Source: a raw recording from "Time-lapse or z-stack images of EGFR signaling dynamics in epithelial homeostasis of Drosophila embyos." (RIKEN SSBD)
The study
The authors use confocal imaging of living Drosophila embryos, from about stage 10-12 onward, to ask how EGFR-ERK signalling and contact with the vitelline membrane bear on epithelial integrity. Control and zygotic Egfr[f24] mutant embryos are filmed intact or after infrared laser wounding; mutant tissue is also filmed as cultured fragments.

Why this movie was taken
It is the mutant wounding case, with a control counterpart. The Egfr[f24] embryo, in ventral view at the start, was wounded at stage 11 by an infrared pulse (150 mW, 0.125 s). Wounds were aimed at the left side of the first thoracic segment, with imaging begun right after; the exact time and image position of the pulse are unknown. Top: Par6-GFP (grey), marking apical epithelial junctions. Bottom: same field, Par6-GFP green, histone-RFP (chromatin) magenta. Maximum projections of 36 planes 0.5 µm apart, so depth is lost; 0.375 µm/pixel; 52 frames, every 5 min, 0-255 min (0 = first frame). Two black frames are missing files. Focus range was shifted during recording; there is no bleaching or drift correction. Smooth green surface haze is probably vitelline membrane autofluorescence.

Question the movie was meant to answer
How do the epithelium and its cells behave over the hours after a laser wound when Egfr is mutant?

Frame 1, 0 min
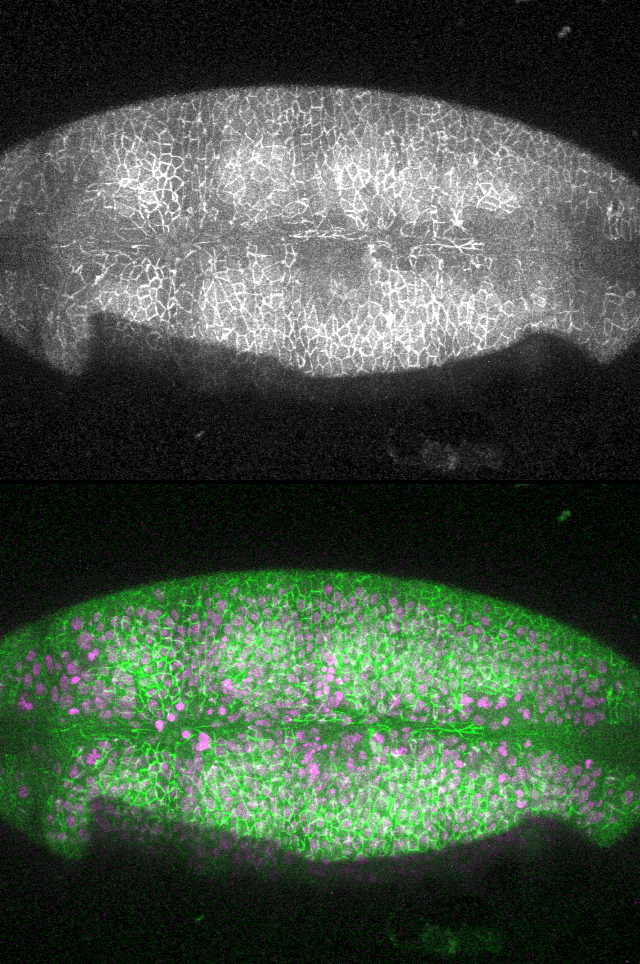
The ventral epidermis of a stage 11 Drosophila embryo is a single-layered epithelium whose cells are joined at their apices by adherens junctions. Par6, part of the apical polarity complex, outlines those apices, and histone-RFP reports the state of each nucleus. At this stage the sheet must stay sealed while cells divide, neuroblasts leave and tracheal pits invaginate. In other work, most epidermal cells of Egfr-null embryos switch on the death gene hid and die from stage 11 (PMC6231689), and healthy older epidermis closes wounds with an actomyosin cable and cell protrusions (PMC3226689). This embryo lacks zygotic Egfr, so the wound tests whether the sheet can contain and repair damage without that signal.

At the start, most of the epithelium is still continuous: Par6 forms closed polygons on both flanks, and nuclei are evenly packed. The wound is probably already present, as a weakly outlined patch of roughly 500 µm² on one side of the midline, about 70 µm behind a group of tight, bright apices that fits a salivary gland placode. The control embryo has a Par6-poor hole with nuclei showing through it at the matching place. The margin here is not yet crisp, so the extent of the damage is uncertain.

Along the ventral midline the cells are drawn into narrow, lengthwise profiles, as in the control. Compact, bright chromatin clusters there, probably a mixture of mitotic and dying cells; one frame cannot separate them. The dark scalloped flank is probably optical shadowing, since faint nuclei continue into it.

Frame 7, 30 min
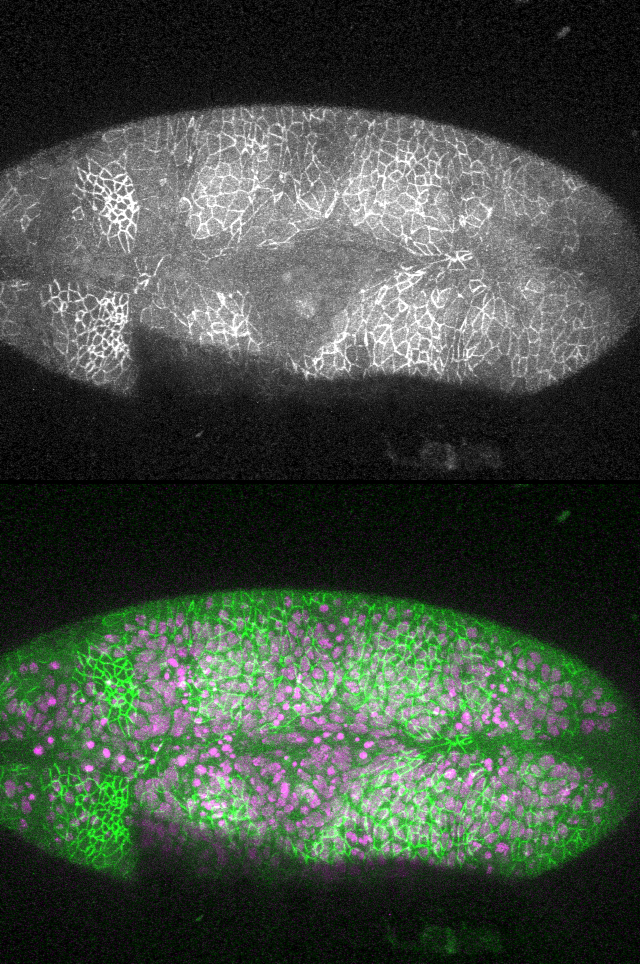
The epithelium is losing continuity: the gap beside the ventral midline, probably the laser wound, enlarges instead of closing. It stays on one flank until about 15 min, then spreads across the midline by 30 min, growing from roughly 500 to 2,200 µm², and part of the narrow midline row of Par6 outlines disappears. Focus alone is unlikely, because the junctions bordering it stay sharp and cells converge on the surviving midline cluster as if under tension. Over the same half hour the control's hole does not close either, but it stays on one flank and its surroundings remain joined. What fails first here is therefore containment of the damage.

Nuclei still occupy the gap, so cells lacking a visible apical network, or deeper tissue, lie there. Compact, bright chromatin covers about twice as much of the area around it as at 0 min, probably including dying cells.

Par6 outlines also fade in bands between blocks of intact cells, while two facing patches toward the head keep a tight, bright network; their place either side of the midline fits salivary gland placodes. Probably tissue tension is pulling a weakened sheet into islands faster than any repair can hold it, with no continuous Par6 ring around the gap.

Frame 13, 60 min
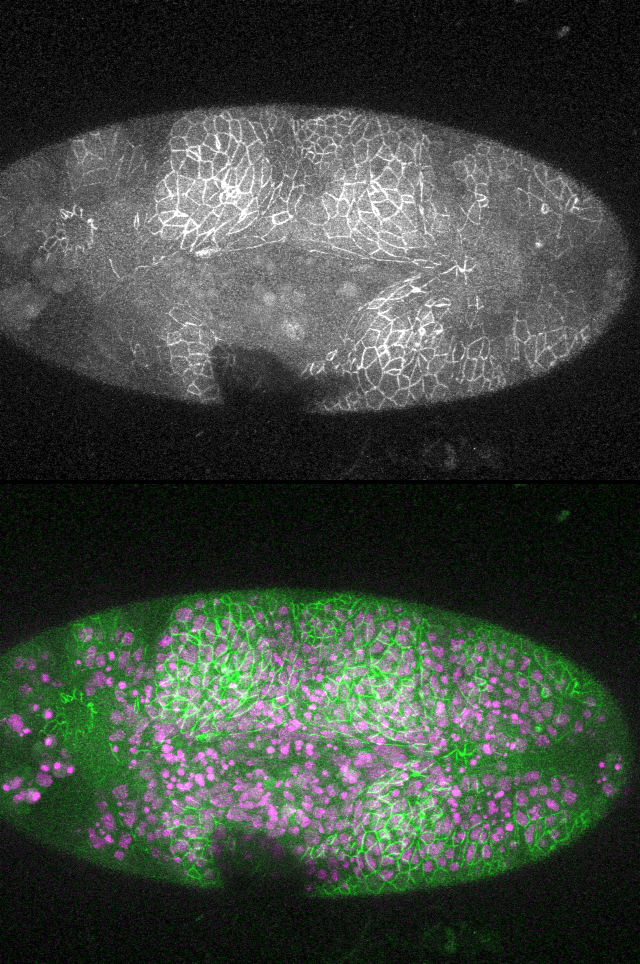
The epithelium now both constricts locally and breaks down, and still does not close. The two placode-like patches shrink their apices while Par6 stays strong, as salivary placodes do when they invaginate in other work (PMC6089598). One condenses by 40 min, shows a bright rim around a dark centre at 45 min, and fragments by 50 min; its partner lags, reduced to a small ring at 60 min. Invagination alone does not explain this, because neighbouring nuclei vanish too, leaving a nearly nucleus-free space across that region by 60 min. In the control, a similar patch keeps constricting within a continuous net for over an hour. Here the tissue is probably detaching or sinking below the imaged depth, so a second breach opens well away from the wound.

The midline gap persists. A long, taut Par6 line now borders one flank, yet the opposite margin is still broken, so no ring encloses the hole. Surviving flank cells have somewhat broader apices, probably stretched as neighbours drop out.

Compact chromatin balls multiply, and rounded clusters with little junctional Par6 gather at the placode end, consistent with widespread apoptosis. Egfr loss probably reduces survival here, though wounding could contribute.

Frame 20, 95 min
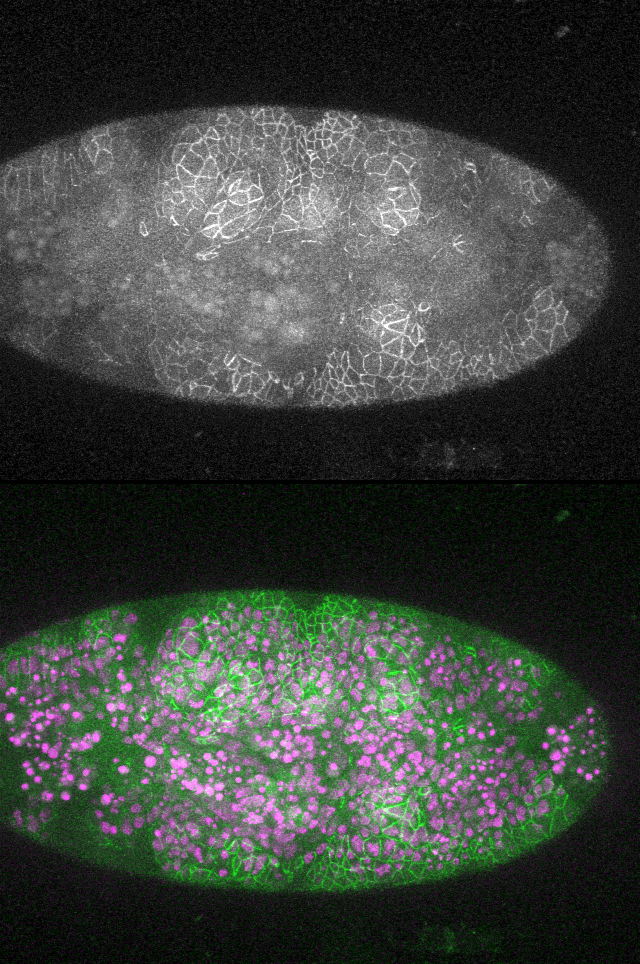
The epithelium is retreating into separate islands, and the gap margin is failing rather than closing. The taut Par6 line along one flank is still visible at 70 min, then breaks up and is almost gone by 95 min. That weakens any reading of it as a working purse-string; it was more likely a stretched edge. The midline cluster where cells converged dwindles to a few Par6 streaks.

Surviving flank patches shrink and become rounded, leaving small groups of strongly outlined, broad cells surrounded by a fainter net. Probably they contract and bulge once released from neighbours, though a changing focal depth could exaggerate the fading. A furrow between two flank blocks deepens and its cells crowd together, so some tissue still folds, probably as a segmental groove; the control forms grooves at this age while its sheet stays whole.

The remaining placode ring is reduced to specks by 65 min. A nucleus-free space spans both former placodes, then from 70 to 95 min compact chromatin balls move into it, so breakdown of the region looks more likely than orderly internalization alone. Compact balls accumulate at both ends, probably apoptotic cells or haemocytes carrying corpses. The dark flank clears at 65 min to reveal intact junctions, supporting optical shadowing.

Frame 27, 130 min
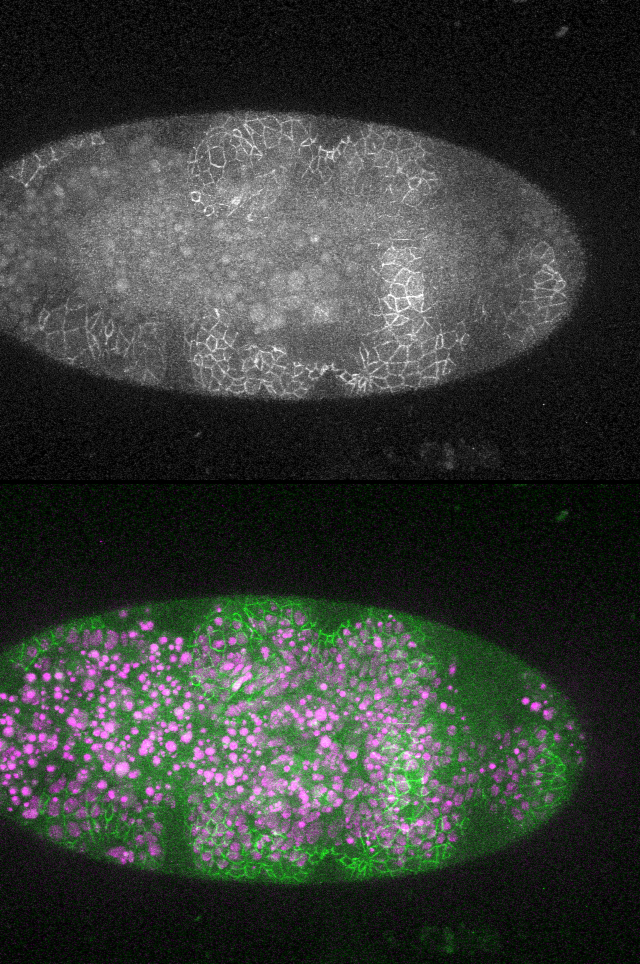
The epithelium is separating into segment-sized blocks, yet one block locally regains cover over the ventral gap. From 105 to 115 min, closed Par6 polygons appear between two facing flank patches until the two nearly meet, and by 130 min a strip of broad cells runs from one flank to about the midline. The sheet has probably slid or spread inward there. The opposite patch meanwhile fades and withdraws to a few faint outlines nearer its own flank by 125-130 min, so rolling of the tissue, or a changed focal depth, is as plausible as closure. The cells stay wide and no Par6 ring encircles the gap, giving no sign of a purse-string.

Elsewhere the sheet still fails. Grooves at matching levels on both flanks become open notches, and nucleus-free clefts separate blocks. The control also folds deeply between segments but keeps a continuous net across the ventral side, so the abnormal step is lost cohesion rather than the folding itself. The elongated midline-side patch dwindles, leaving a few small Par6 rings, perhaps rounded-up fragments.

Between 105 and 130 min, compact chromatin bodies fill much of the head end and its neighbouring cleft. Dying cells or corpse-laden haemocytes probably spread through the breached tissue.

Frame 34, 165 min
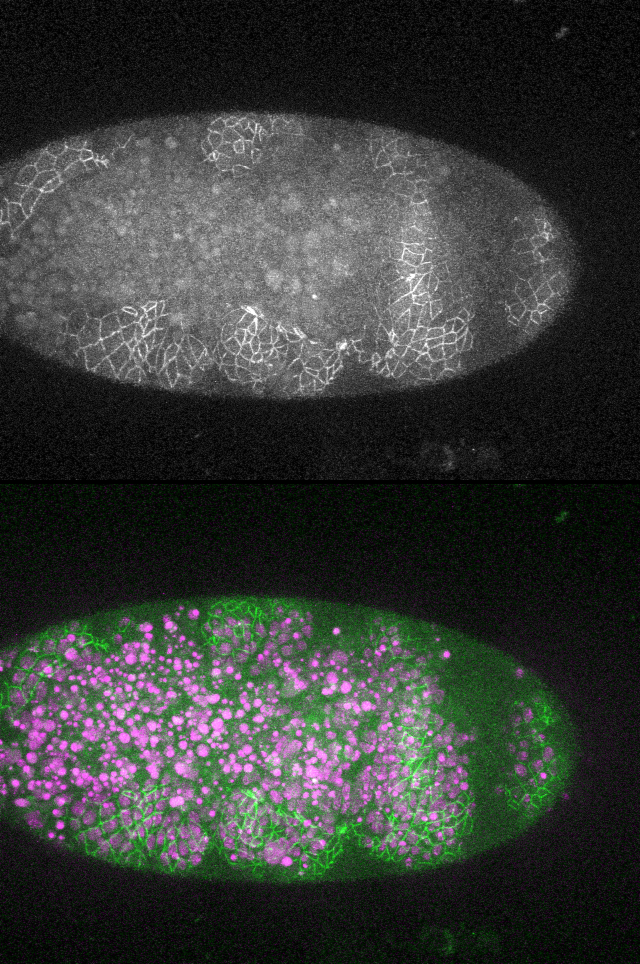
The surviving epithelium is regrouping into cohesive patches, while the uncovered ventral region fills with apparently dying cells. The transverse strip lengthens and narrows, and by 160–165 min a thin chain of Par6 outlines nearly links both flanks. This strengthens the case for local bridging, probably by stretching and sliding, although the rest of the gap stays open and no ring encloses it.

On one flank, the cleft between two blocks narrows from about 150 min until their edges almost meet, as broad, outlined cells come into view. The opposite central block shrinks to a rounded cap, so a lateral shift or roll may contribute. Yet another patch on that side gains outlines, so whole-embryo rolling alone does not fit. The nucleus-free gap isolating the end cap clears and widens, so cohesion is recovering only locally.

Large, diffuse nuclei persist beneath the Par6 nets, whereas compact chromatin spheres spread into the central uncovered area. Probably apoptosis or corpse dispersal spares the cells that remain epithelial.

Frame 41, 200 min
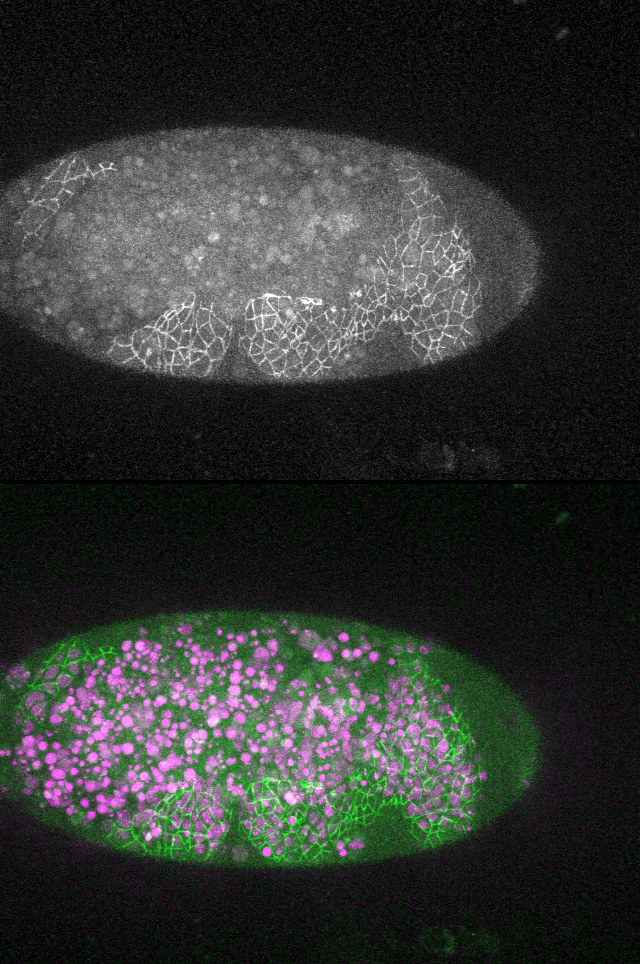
The surviving epithelium consolidates on one flank without sealing the ventral gap. The transverse strip's base broadens into a sheet of polygonal cells, and by 195-200 min a net of narrower Par6-outlined apices joins it to the neighbouring flank block, arching over the old notch. Adhesion evidently still lets blocks hold together, but the next cleft stays open. The middle block gains a bright, straight Par6 edge facing the gap, probably a contracted or folded margin; it encircles nothing.

The opposite central cap dwindles and is gone by 200 min, and the end cap vanishes between 180 and 190 min. The embryo's outline also narrows, so a shallower focus could hide these edge patches. The middle block moves about 7 µm toward the other flank over the interval, so some rolling is also likely; the control's midline rolls aside too, so this motion need not come from Egfr loss.

A large rounded body with diffuse chromatin and a compact ball at its side is seen over the middle block at 165-170 min and, if it is the same one, beside the end cap at 180 min. Moving that far in minutes suggests passive drift in the fluid beneath the vitelline membrane, probably as a shed cell or cell clump. Compact chromatin spheres still fill the uncovered centre, so death or corpse accumulation there is not resolved.

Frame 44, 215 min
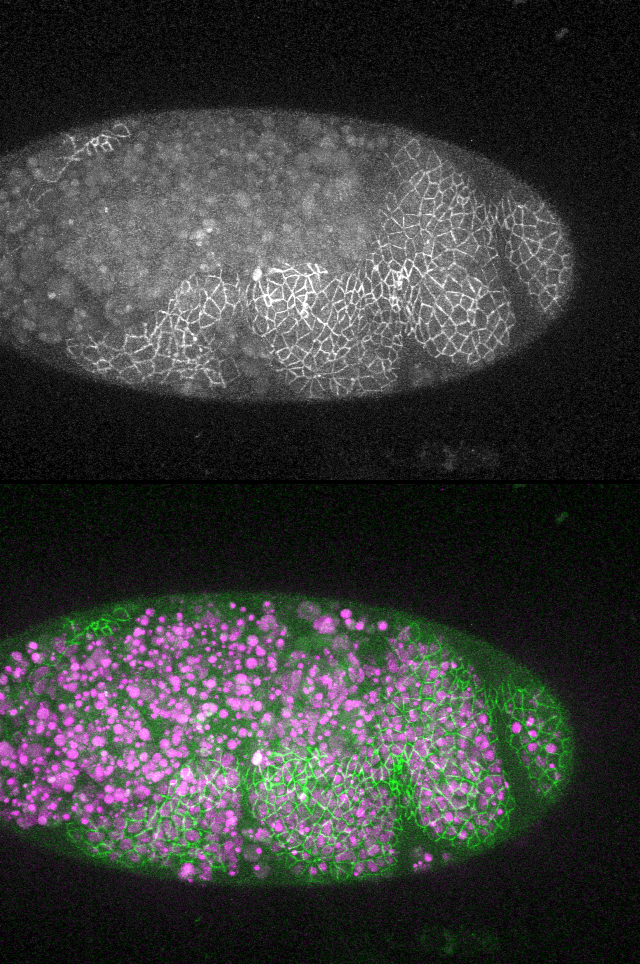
The surviving epithelium continues to hold together on one flank while the ventral gap stays open. The end cap is back by 205 min as the embryo's outline widens, so its earlier disappearance was a focus effect, not tissue loss. Some of the apparent enlargement of the other blocks probably has the same cause.

Beyond that, the transverse sheet and middle block now share a continuous net of crowded, narrow Par6 outlines, and the next block's gap-facing corner nearly meets the middle block over the remaining cleft. The cells evidently retain polarity and adhesion, probably letting neighbouring blocks pull or slide together. The middle block's straight bright edge breaks into small polygons by 215 min, favouring a fold or crowded margin over a contractile cable.

On the opposite flank, the last sizeable patch shrinks to a short chain, and the central cap does not return despite the wider outline; rolling or retraction remains likely. Compact chromatin still fills the uncovered centre, with no advancing epithelial cover there.

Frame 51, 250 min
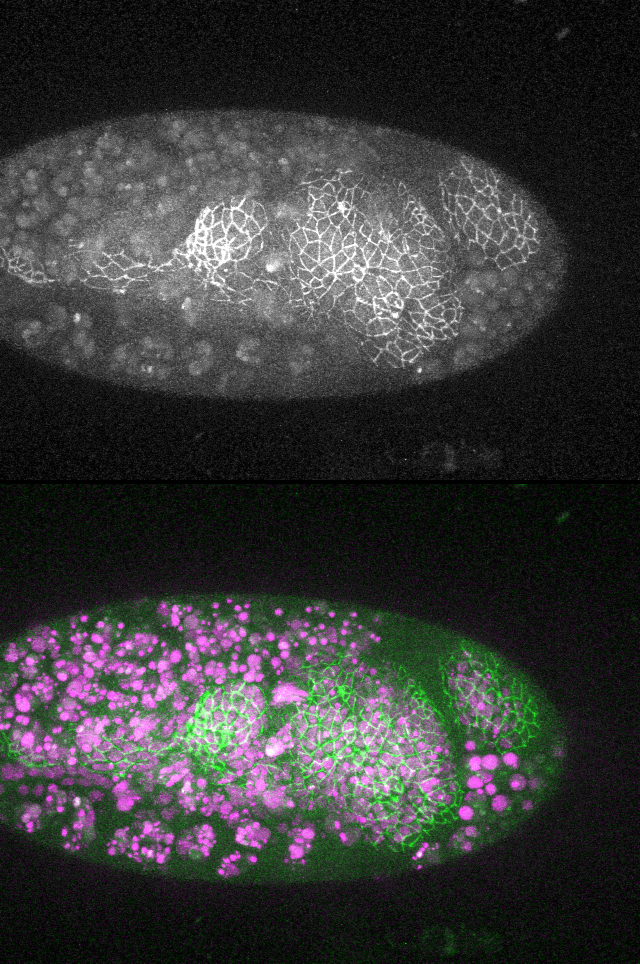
The remaining epithelium is carried as a mass across the embryo while its blocks contract into islands. From 220 to 230 min the opposite flank's last chain and the end cap slip out of view, and the flank blocks move inward and toward that end. With the embryo's outline steady, this favours rolling or sliding inside the vitelline membrane. The end patch at 250 min is therefore probably the former transverse sheet, not the returned cap.

The flank blocks' far edges are now exposed, with no Par6 net beyond them, only large round nuclei and clumps of compact chromatin bodies, perhaps corpse-filled haemocytes. The sheet thus probably lacks cover on both sides.

One block tightens into a bright dome of crowded apices trailing a thin, stretched chain, as expected of tissue contracting once unanchored. Clefts flanking the middle block widen by 245–250 min, so the joining I described at 215 min did not last. Polarity persists within islands, but the ventral gap does not close.

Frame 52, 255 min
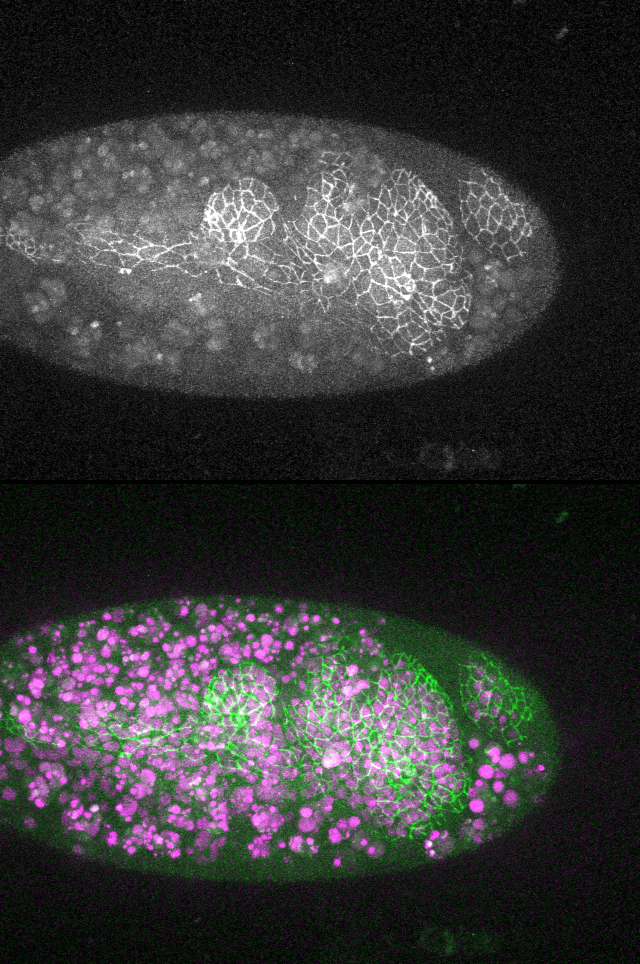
The remaining epithelium ends the movie as contracted but still polarized islands, with no sealed ventral surface. The main flank blocks shift by about 8 µm within a nearly steady embryo outline, and the end patch is carried about 5 µm farther toward the margin. This continues the rolling or sliding, although unequal displacements imply some deformation too.

As the dome turns, the crowding along its near edge opens into larger Par6 polygons converging on a bright focus at its base. Part of its earlier tightness was therefore probably an oblique view, though it remains rounded. Stretched cells below it form a loose net toward the middle block, so that cleft is partly bridged rather than a clean separation.

Clustered compact chromatin, probably apoptotic debris partly inside haemocytes, surrounds the islands. Over 255 min, the epithelium keeps local polarity and adhesion but loses tissue-wide continuity. The wounded control keeps a continuous segmented sheet over a similar time, so a wound alone does not normally cause this. Without an unwounded mutant, the movie cannot say whether the wound triggered the collapse or Egfr loss alone would have produced it.

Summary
A single-layered epidermis stays sealed when polarized cells adhere, share tension and replace or close over lost neighbours. Here Par6 first outlines a mostly continuous sheet with a weakly outlined patch beside the midline, which is probably the laser wound because the control has a similar hole at the matching place. By 30 min the gap has grown about fourfold and crossed the midline. By 60 min compact chromatin has multiplied, and two probable salivary placodes constrict and then vanish by 65 min together with neighbouring nuclei, opening a second breach toward the head. The taut Par6 line along one wound margin breaks up by 95 min.

From 105 to 165 min the sheet separates into blocks, while a strip of cells partly bridges the gap. Blocks on one flank join into a larger net by 215 min, but clefts reopen by 250 min. Rolling or sliding carries the mass across the embryo, and focus changes hide or reveal edge patches. At 255 min polarized islands remain amid compact chromatin, probably apoptotic debris partly inside haemocytes.

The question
The mutant epithelium does not restore a continuous surface. Its gap widens (0-60 min), bridging is local and incomplete (105-215 min), and the tissue ends as islands (255 min). No continuous Par6 ring appears, but without an actin or myosin marker a purse-string cannot be excluded. Surviving cells keep apical junctions, while uncovered regions fill with compact chromatin, probably from apoptosis.

The control's hole also stays open for at least 115 min, yet it remains small, and the surrounding sheet stays joined and forms normal segmental grooves. The clearest difference is therefore that the mutant fails to contain damage, rather than that it closes a wound more slowly. The movie answers the question partly. One embryo of each kind is compared, the wound is identified only by its matching position, rolling and focus changes obscure individual patches, and no unwounded mutant is shown, so wound-triggered and spontaneous breakdown cannot be separated.

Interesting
1. Breakdown has at least two sites: the probable wound (0-30 min) and the placode region about 70 µm toward the head (45-65 min). Mutant tissue may fail wherever it is strained, with the wound only one starting point. Confidence is moderate for the two sites and low for the cause. Filming unwounded mutants, and wounding mutants at other places, would test it.

2. The sheet splits into roughly segment-sized blocks (130-165 min), while the control folds deeply between segments without splitting. Grooves may be weak points where tension exceeds adhesion when Egfr is missing. Confidence is moderate for the pattern and low for the cause. Engrailed and E-cadherin reporters would locate the breaks, and laser cuts or reduced myosin activity would test the role of tension.

3. Large, diffuse nuclei persist under Par6 nets, while compact chromatin dominates uncovered regions (165-255 min). Epithelial contact may support survival, or dying cells may simply lose Par6 and leave the sheet. In other work, Egfr-null epidermis raises hid and dies widely from stage 11 (PMC6231689), so death could come first. Confidence is moderate for the association only, because projection mixes depths. A live caspase sensor with a haemocyte marker would show the order of events, and blocking apoptosis would test whether death causes the breaks.

